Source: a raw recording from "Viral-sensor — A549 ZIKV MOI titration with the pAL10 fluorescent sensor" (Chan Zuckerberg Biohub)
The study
Live A549 human lung adenocarcinoma cells carrying the pAL10 fluorescent (GFP) Zika-virus sensor were imaged over time on a Dragonfly confocal. One uninfected well (03) and wells given Zika virus at MOI 5 (04), 1 (05) and 0.2 (06) were filmed, 16 fields each. Not stated in the record, from general knowledge: flavivirus sensors of this kind are anchored in the endoplasmic reticulum and move into the nucleus once cut by the viral protease.

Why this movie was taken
It is one field of the MOI 5 well, in a collection made to compare doses; nobody chose it for what it shows. Left: pAL10 fluorescence (white). Right: label-free phase of the same field, one plane. 0.412 µm per pixel; 100 frames, 30 min apart, 0 to 49.5 h after the first frame; time since infection is not recorded. Fluorescence is a projection that may not span the cells' whole depth, shown with gamma 0.7 and fixed contrast; the brightest parts can saturate. Bleaching, drift and focus are uncorrected. Fields of one well can overlap, so they are not independent replicates.

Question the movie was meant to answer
Do the sensor's brightness and location, and the cells' appearance, change over time at this virus dose, and if so when and in which cells?

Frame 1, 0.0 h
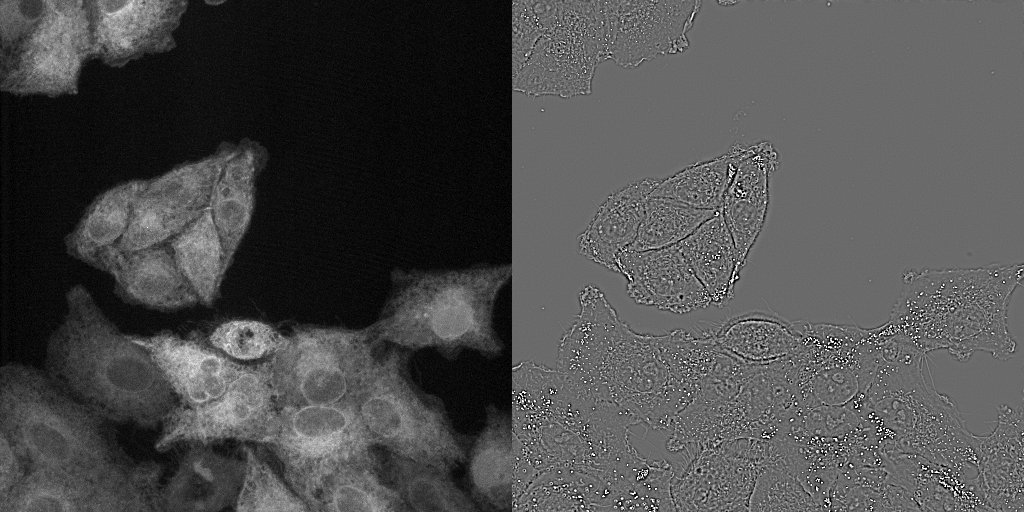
These A549 lung carcinoma cells carry a GFP sensor that, if it resembles other flavivirus reporters, is tethered in the ER membrane. Zika virus translates its genome as one polyprotein at the ER, and the viral NS2B-NS3 protease cuts it there. Cutting the sensor should free GFP to enter the nucleus, so the movie probes when each cell builds up protease activity and what then happens to it.

Most cells still hold the sensor in the ER: it forms a fine cytoplasmic meshwork and rims the nuclear envelopes, leaving the nuclear interiors dimmer. Brightness differs between neighbours, probably through unequal expression. Two cells at the edge of the lower group already have nuclei brighter than their cytoplasm: one only slightly, by about 1.2 times, the other, cut by the field boundary, with a smooth, rimless fill. That could be early cleavage, but time since infection is unknown, and sensor lying above or below a nucleus could add to the projection, least convincingly for the smooth one.

The cells are spread and attached, some in a compact island and others in a looser sheet rich in refractile granules, perhaps lipid droplets or vesicles. One cell has a lobed or multiple nucleus, not unusual in a cancer line. A rounded cell with thin fibres around it excludes the sensor from central clumps, probably condensed chromosomes in mitosis. Widespread infection damage is not evident.

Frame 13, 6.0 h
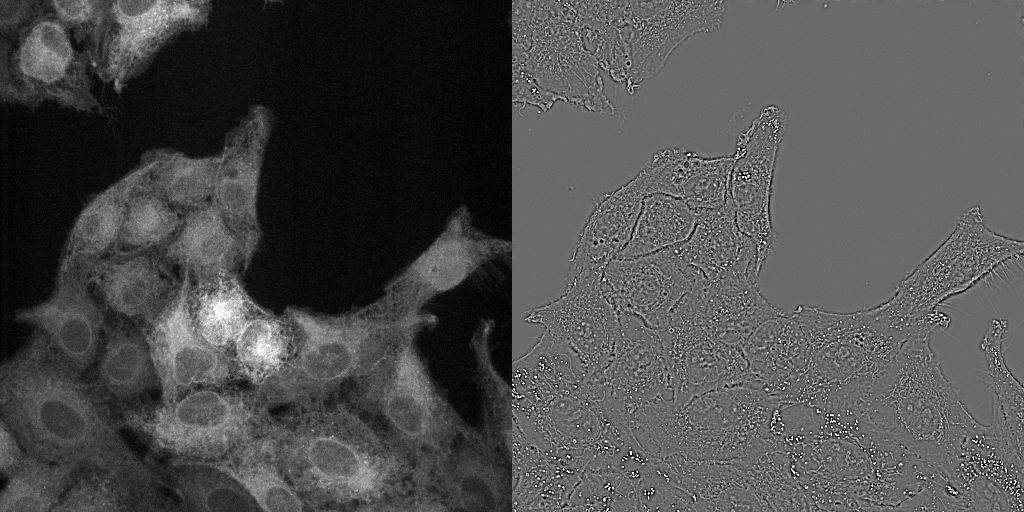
The culture is still growing and moving, with no broad switch to nuclear sensor. The rounded cell was indeed in mitosis: by 1 h two daughters occupy its place, and they flatten slowly while staying neighbours. Their brightness is not good evidence of cleavage. The sensor remains a dense ER network around rimmed, dimmer nuclei, so compact ER stacked in the projection, plus high inherited expression, probably explains it. A dim cell in the lower sheet rounds up at 4 h with a chromosome-like bar that excludes sensor, and two smaller cells have replaced it by 4.5 h.

The island's cells spread and meet the sheet, closing the gap between them. The edge cell with the bright nucleus keeps that pattern as it elongates, which makes a passing fluctuation less likely but does not prove protease activity. In the upper group, a spread cell pulls in by 5.5 h, leaving a fan of retraction fibres around a sensor-excluding centre, and at 6 h a compact cell with a small rimmed nucleus sits in its place. Mitosis, with a sister probably beyond the field, explains this brightening better than sensor release.

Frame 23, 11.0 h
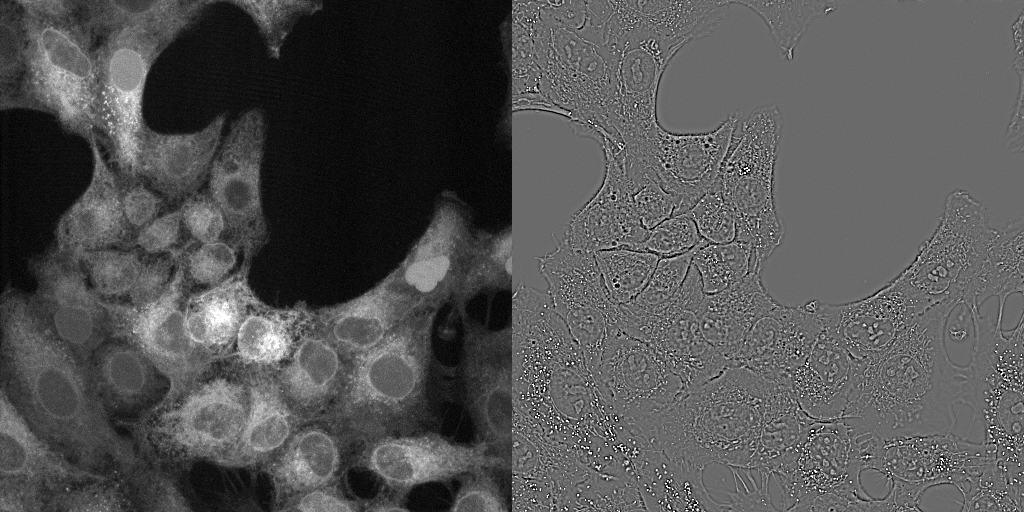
Cleaved sensor is now probably entering the nucleus in a few cells while most of the culture stays healthy enough to divide. The edge cell, whose nucleus was only about 1.1 times brighter than its cytoplasm at 6 h, first goes through mitosis. At 6.5 h it rounds among retraction fibres with a sensor-excluding, chromosome-like mass inside, and at 7 h two daughters are joined by a thin strand, with no distinctly bright nucleus. One daughter's nucleus stands out by 8 h and climbs to about 1.7 times its cytoplasm at 9.5 h and 2.3 times at 11 h, evenly filled above a still visible cytoplasm. That is what GFP freed from the ER by NS2B-NS3 should do, and a sustained fill fits poorly with overlying ER. The sister beside it fills too.

In the upper group, an elongated cell's nucleus fills by 11 h, while its neighbour, probably the recent daughter, keeps a rimmed, dim nucleus.

Several other cells round up and divide, and their daughters rebuild rimmed nuclei, showing that entry into division is not broadly blocked. The upper group also migrates down and joins the island.

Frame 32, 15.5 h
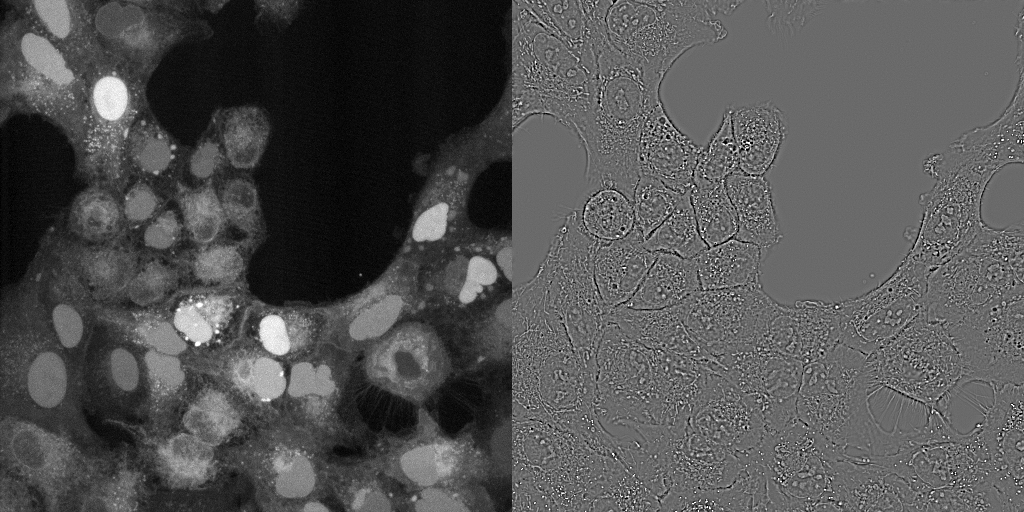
Cleaved sensor now accumulates in most nuclei, so NS2B-NS3 activity has probably crossed a detectable level across the culture within hours, as near-synchronous infection at MOI 5 could produce. In the bright sisters, the nuclei overtake the ER between about 12 and 14 h; across the sheet, nuclear rims disappear into even fills as the ER meshwork fades, indicating relocation rather than simple brightening. Several island cells and recent daughters keep the ER pattern, perhaps through later infection or slower cleavage.

Some nuclei become lobed or crescent-shaped. One sister's nucleus curves around a dimmer juxtanuclear mass, possibly ER remodelled into a viral replication compartment, as described in other flavivirus infections. Its sister gathers bright perinuclear puncta from 13 h, of unknown identity.

Protease activity does not block mitotic entry: a large cell with a filled nucleus at 14 h disperses that signal by 15 h, then rounds around a sensor-excluding, chromosome-like mass. Phase shows no widespread cell loss.

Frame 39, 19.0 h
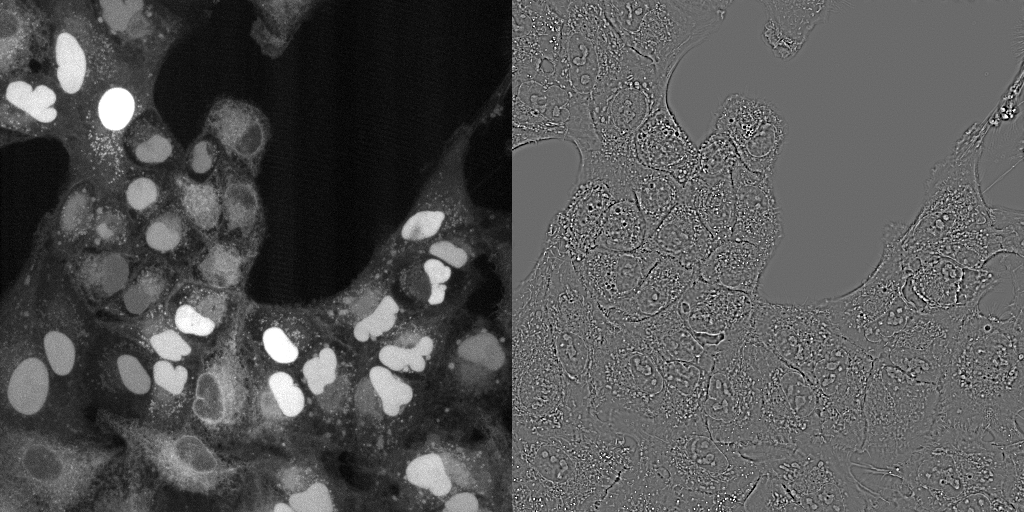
Infected cells now seem to be remodelling their cytoplasm as cleaved sensor keeps accumulating in their nuclei. The mitotic cell with dispersed signal answers a useful question: it has split into two daughters by 16 h, and by 16.5 h both nuclei are filled again. Free GFP probably re-entered as the envelopes re-formed, so sensor release did not prevent this cell completing mitosis. From 17 h a smooth juxtanuclear mass appears beside each new nucleus, which becomes indented and lobed. Similar masses lie in the hollows of other bent nuclei, suggesting that compacted ER or a replication compartment presses on them, though cytoskeletal pulling could contribute.

The bright perinuclear puncta were transient: they fade from the first sister by 16.5 h, and a neighbour's are mostly gone by 18 h.

Several island nuclei brighten, while a rimmed pair in the lower sheet retains ER sensor, so timing still differs between cells. A rounded island cell also divides by 16 h. The first signs of cytoplasmic injury appear too: by about 18 h two filled cells at the island's upper end sit inside sensor-poor halos, perhaps early vacuolation or contraction, and refractile granules gather at the far edge of the sheet by 18.5 h. Most cells stay attached.

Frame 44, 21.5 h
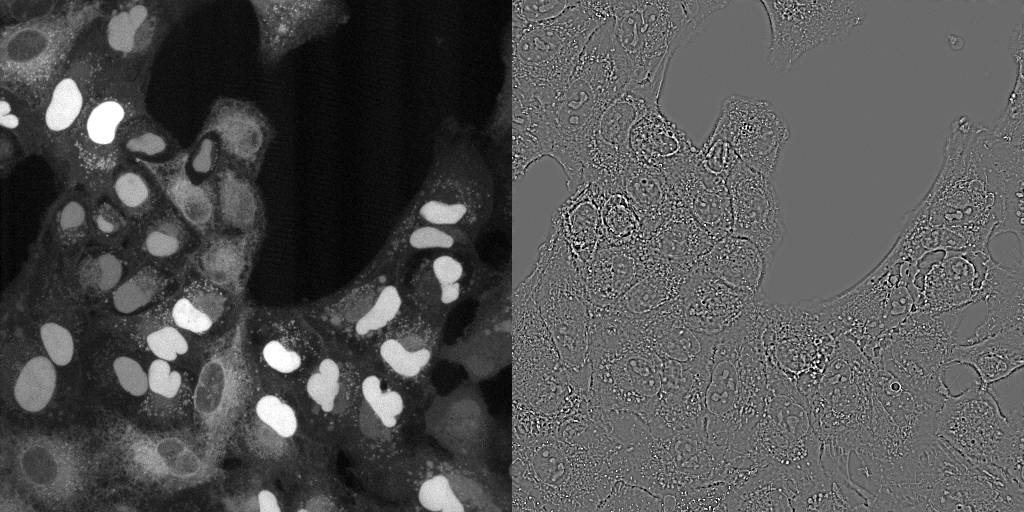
Cytoplasmic injury is probably now appearing in individual cells that have cleaved the sensor, although nearly all remain attached. From 19.5 h, two adjacent cells at the island's outer edge, probably the daughters from the 16 h division, become strongly refractile; by 21.5 h their small nuclei sit in cytoplasm largely stripped of ER signal. The two cells at the island's upper end keep sensor-poor halos around filled nuclei. ER-derived vacuoles, described in other Zika-infected cells (PMC6971992), could exclude the sensor this way, but contraction or loss of uncleaved sensor could look similar. Refractile bodies also ring a bright nucleus in the lower sheet, so the change is local rather than a focus shift.

An infected cell at the sheet's far side still enters mitosis. Its filled nucleus gives way to evenly spread GFP at 21 h, and by 21.5 h two bodies are joined by a narrow bridge, so the gaps opening beside them come partly from division rather than damage.

Not all puncta are transient: beside the brightest nucleus they gather into a compact cluster while that nucleus becomes kidney-shaped, perhaps through organelle crowding or cytoskeletal pull.

Several cells on the island's free side and the pair in the lower sheet keep rimmed nuclei, so cleavage remains low there.

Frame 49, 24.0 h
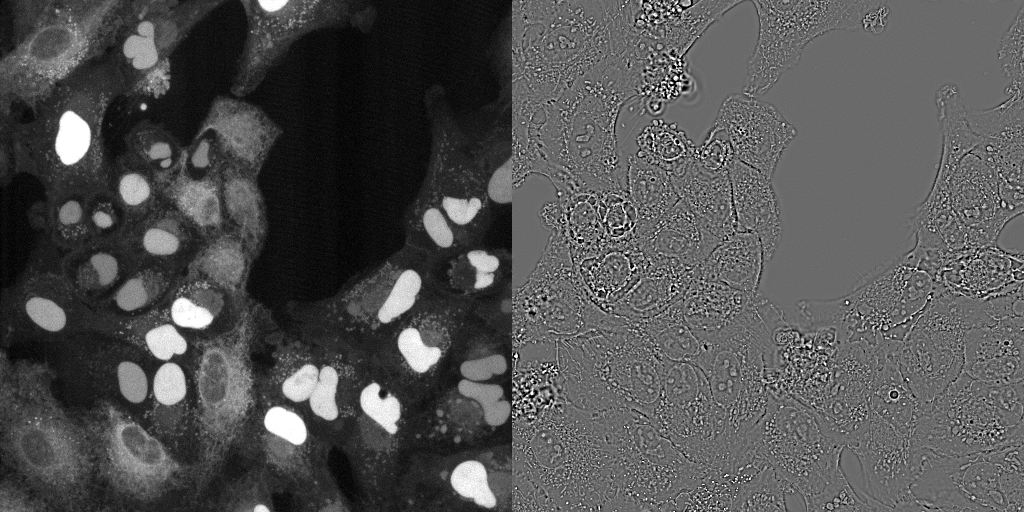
Some cells that cleaved the sensor are now dying, and the collapse is abrupt. The cell with the brightest, kidney-shaped nucleus looks attached at 21.5 h; by 22 h its nucleus has shrunk amid blebs, and by 22.5 h the nuclear GFP is gone, leaving a refractile cluster. Blebbing suggests apoptosis, while losing soluble GFP suggests membrane rupture; these frames cannot separate apoptosis with secondary lysis from pyroptosis-like death. A large, only moderately bright nucleus at the sheet's outer edge is lost similarly by 22.5 h, whereas an intensely bright neighbour of the first cell survives, so sensor brightness alone does not predict death.

The lower-sheet cell ringed by refractile bodies contracts by 24 h, its nucleus dimming but still visible, so it may follow. A third cell beside the two vacuole-like island cells develops the same refractile ring, yet the original pair persists: this state need not kill quickly. Rimmed-nucleus cells remain spread. At the sheet's far side both daughters of the dividing cell have filled nuclei by 22 h and the gap beside them closes, so infected cells are still completing mitosis while others die.

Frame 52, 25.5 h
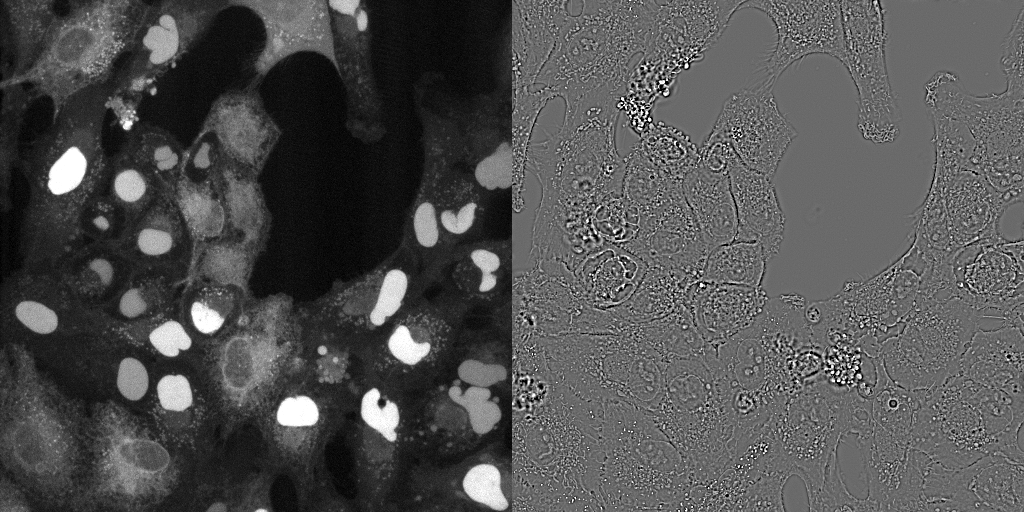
Death is spreading among cells that have cleaved the sensor. The contracting lower-sheet cell flagged at 24 h does follow: its nucleus collapses to a small bright remnant by 24.5 h. The touching neighbour's nucleus is still whole then, blebbed at 25 h and gone by 25.5 h, leaving rounded GFP bodies in refractile debris. This quick succession could reflect shared infection timing or a signal from the dying neighbour. Fragmentation into bodies favours apoptosis, though lysis may finish it.

At the island's outer edge, one of the two adjacent refractile cells loses its nuclear signal by 25.5 h while the other's nucleus shrinks, so the vacuole-like state can precede death by hours. A bright-nucleus island cell now rounds inside a widening sensor-poor halo.

At the upper edge, a nucleus bright at 25 h gives way to evenly bright cytoplasm, consistent with mitotic entry or nuclear rupture; the nucleus may instead have left the field. Rimmed-nucleus cells remain spread, and one extends into the gap.

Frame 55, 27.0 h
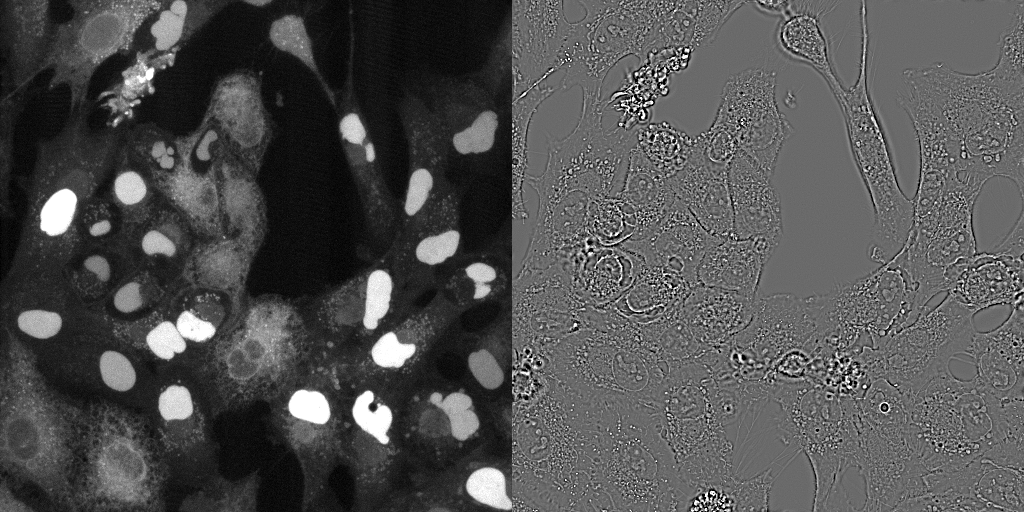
The infected culture keeps reshaping itself while cells die one by one. At the right of the gap, a cell's deeply bent, sensor-filled nucleus opens into a smooth bean between 26 and 26.5 h. Its indentation was therefore reversible, which fits shifting cytoskeletal or organelle pressure better than permanent damage. In the island, more filled nuclei become crescents beside sensor-poor halos, and the nucleus at its upper end splits into lobes, so the vacuole-like change is spreading without immediate lysis.

The upper-edge cell with evenly distributed GFP pulls in, leaving a fan of retraction fibres at 26 h, and becomes a tethered, pear-shaped body by 27 h. Retained GFP suggests its membrane is still sealed. The retraction fibres make mitosis likelier than lasting nuclear rupture, although no chromosome-like mass is visible. Its neighbour, nucleus filled, still crawls across the gap and reaches the opposite sheet, so cleavage has not stopped motility.

A cell at the lower edge becomes a refractile cluster, probably dying, while the sheet's earlier corpse loses its GFP bodies. Rimmed-nucleus cells persist, though one nucleus becomes lobed.

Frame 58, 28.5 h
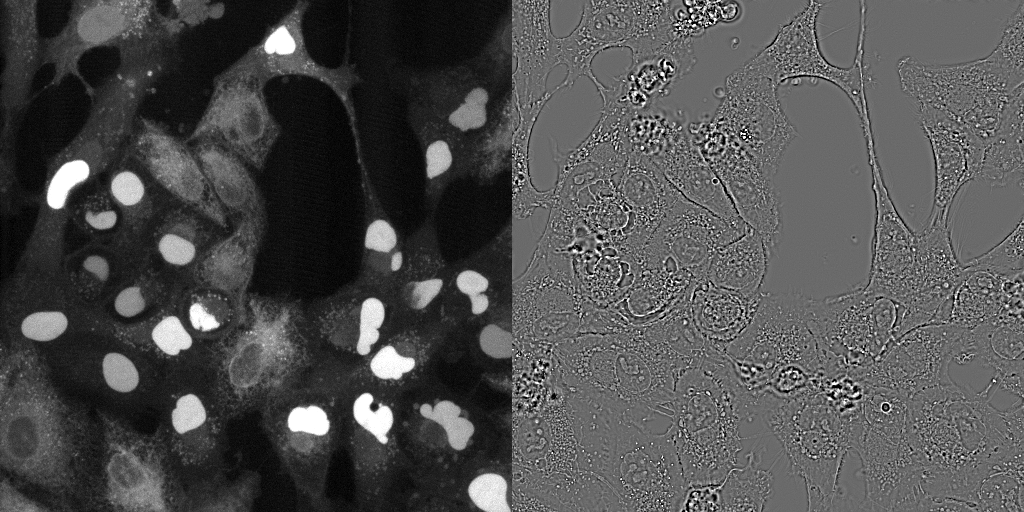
Vacuole-like injury now ends in death for the pair at the island's upper end. The cell with the crescent-shaped nucleus loses its nuclear GFP by 27.5 h and the one with the lobed nucleus by 28 h, each leaving a refractile granular patch. Having carried sensor-poor halos since about 18 h, they decline slowly and lyse quickly. In another haloed cell, the bright nucleus shrinks into irregular fragments, so it may be next. The upper group also loses a cell: a bright, lobed nucleus present at 27 h is gone by 27.5 h, with weakly fluorescent bodies and blebs in its place at 28 h.

Beside it, an ER-pattern cell releases its sensor late. Its nucleus rises from about 0.8 times its cytoplasm at 27 h to 1.4 times at 28.5 h as the rim is lost in an even fill, so later infection or slower cleavage explains at least one holdout.

The pear-shaped upper cell respreads as its nucleus refills from 27.5 h and is intense by 28.5 h, as expected after mitosis with a sister beyond the field, though transient rupture and repair remain possible.

The cell that crossed the gap draws its body into the opposite sheet, trailing a thin fibre, so cleavage has not stopped contractility. Nearby, one filled nucleus shrinks and dims along one side at 28.5 h, perhaps early leakage or compression.

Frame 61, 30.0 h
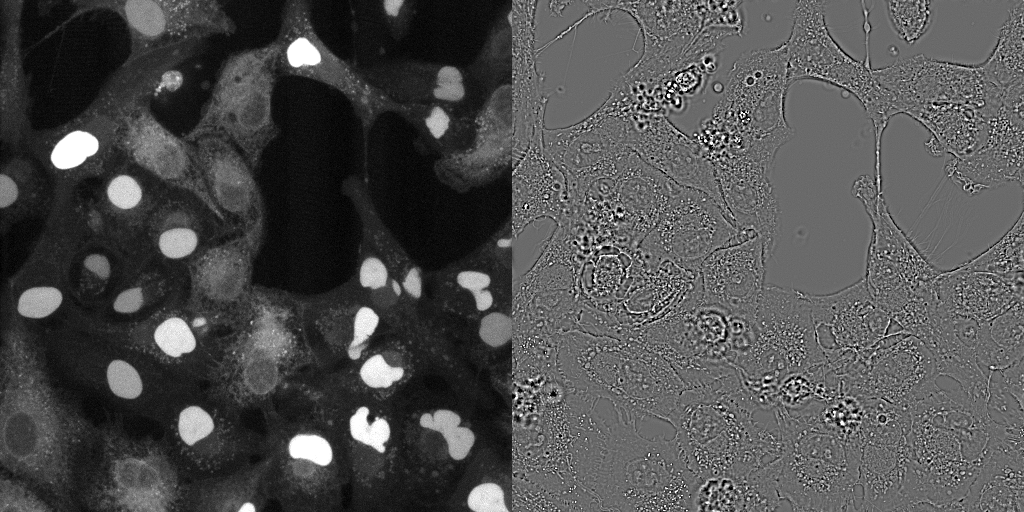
Vacuole-like injury again ends in rapid lysis, now in two more island cells. In the haloed cell flagged at 28.5 h, the nucleus is still breaking into irregular pieces at 29 h inside a ring of ER-like puncta. It packs against its neighbour at 29.5 h, and by 30 h nearly all its GFP is gone from a blebbing, refractile body. A nearby cell with a crescent nucleus, the survivor of the refractile pair at the island's outer edge, shrinks and dims from 29.5 h, leaving only a faint trace. Two other haloed neighbours keep their nuclear GFP, so this state still has no fixed time to death.

The nucleus suspected of leakage at 28.5 h is smaller and bright again at 29 h, with one edge still faint at 29.5 h and nearly even by 30 h. Its cytoplasm shows no added glow, so compression or folding is likelier. The bent nucleus at the island's free side also straightens into an oval as its cell moves.

Among the late ER-pattern cells, the upper-group nucleus that began to fill reaches about twice its cytoplasm by 30 h. A few others lose some rim contrast, perhaps beginning cleavage, while the rest stay dark inside. The right-hand sheet reaches the bridging cell, so infected cells still migrate.

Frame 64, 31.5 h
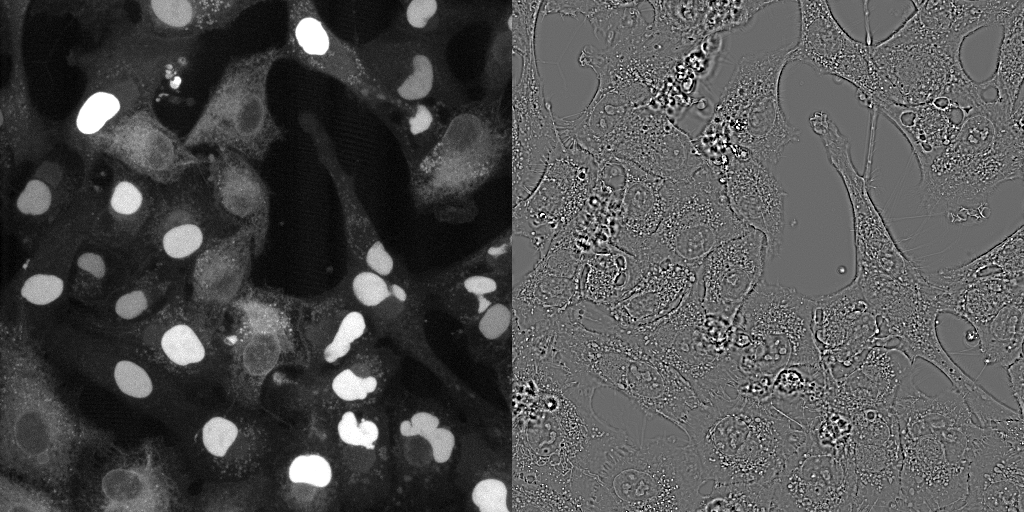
Killing by the virus pauses here: I see no further loss of a sensor-filled nucleus, and the infected survivors keep remodelling and crawling. The bent or lobed nuclei in the lower sheet and the two haloed island cells all retain GFP, so a deformed nucleus or vacuole-like halo can persist while the cell stays sealed.

The cell at the right of the gap drives a long, blunt-tipped protrusion up into the open space. Its wedge-shaped nucleus slides past a neighbour's and widens into a teardrop, while a long tail stretches behind. Adhesion and actomyosin traction therefore probably still work well after protease release of GFP.

An ER-pattern cell also migrates into the right-hand gap, then pulls back its lobe, leaving a faint refractile remnant. In the central ER-pattern cell the nuclear rim stays distinct beside a punctate ER mass, so the loss of rim contrast noted at 30 h was not cleavage here. Late infection, interferon restriction or escape from infection could explain such holdouts.

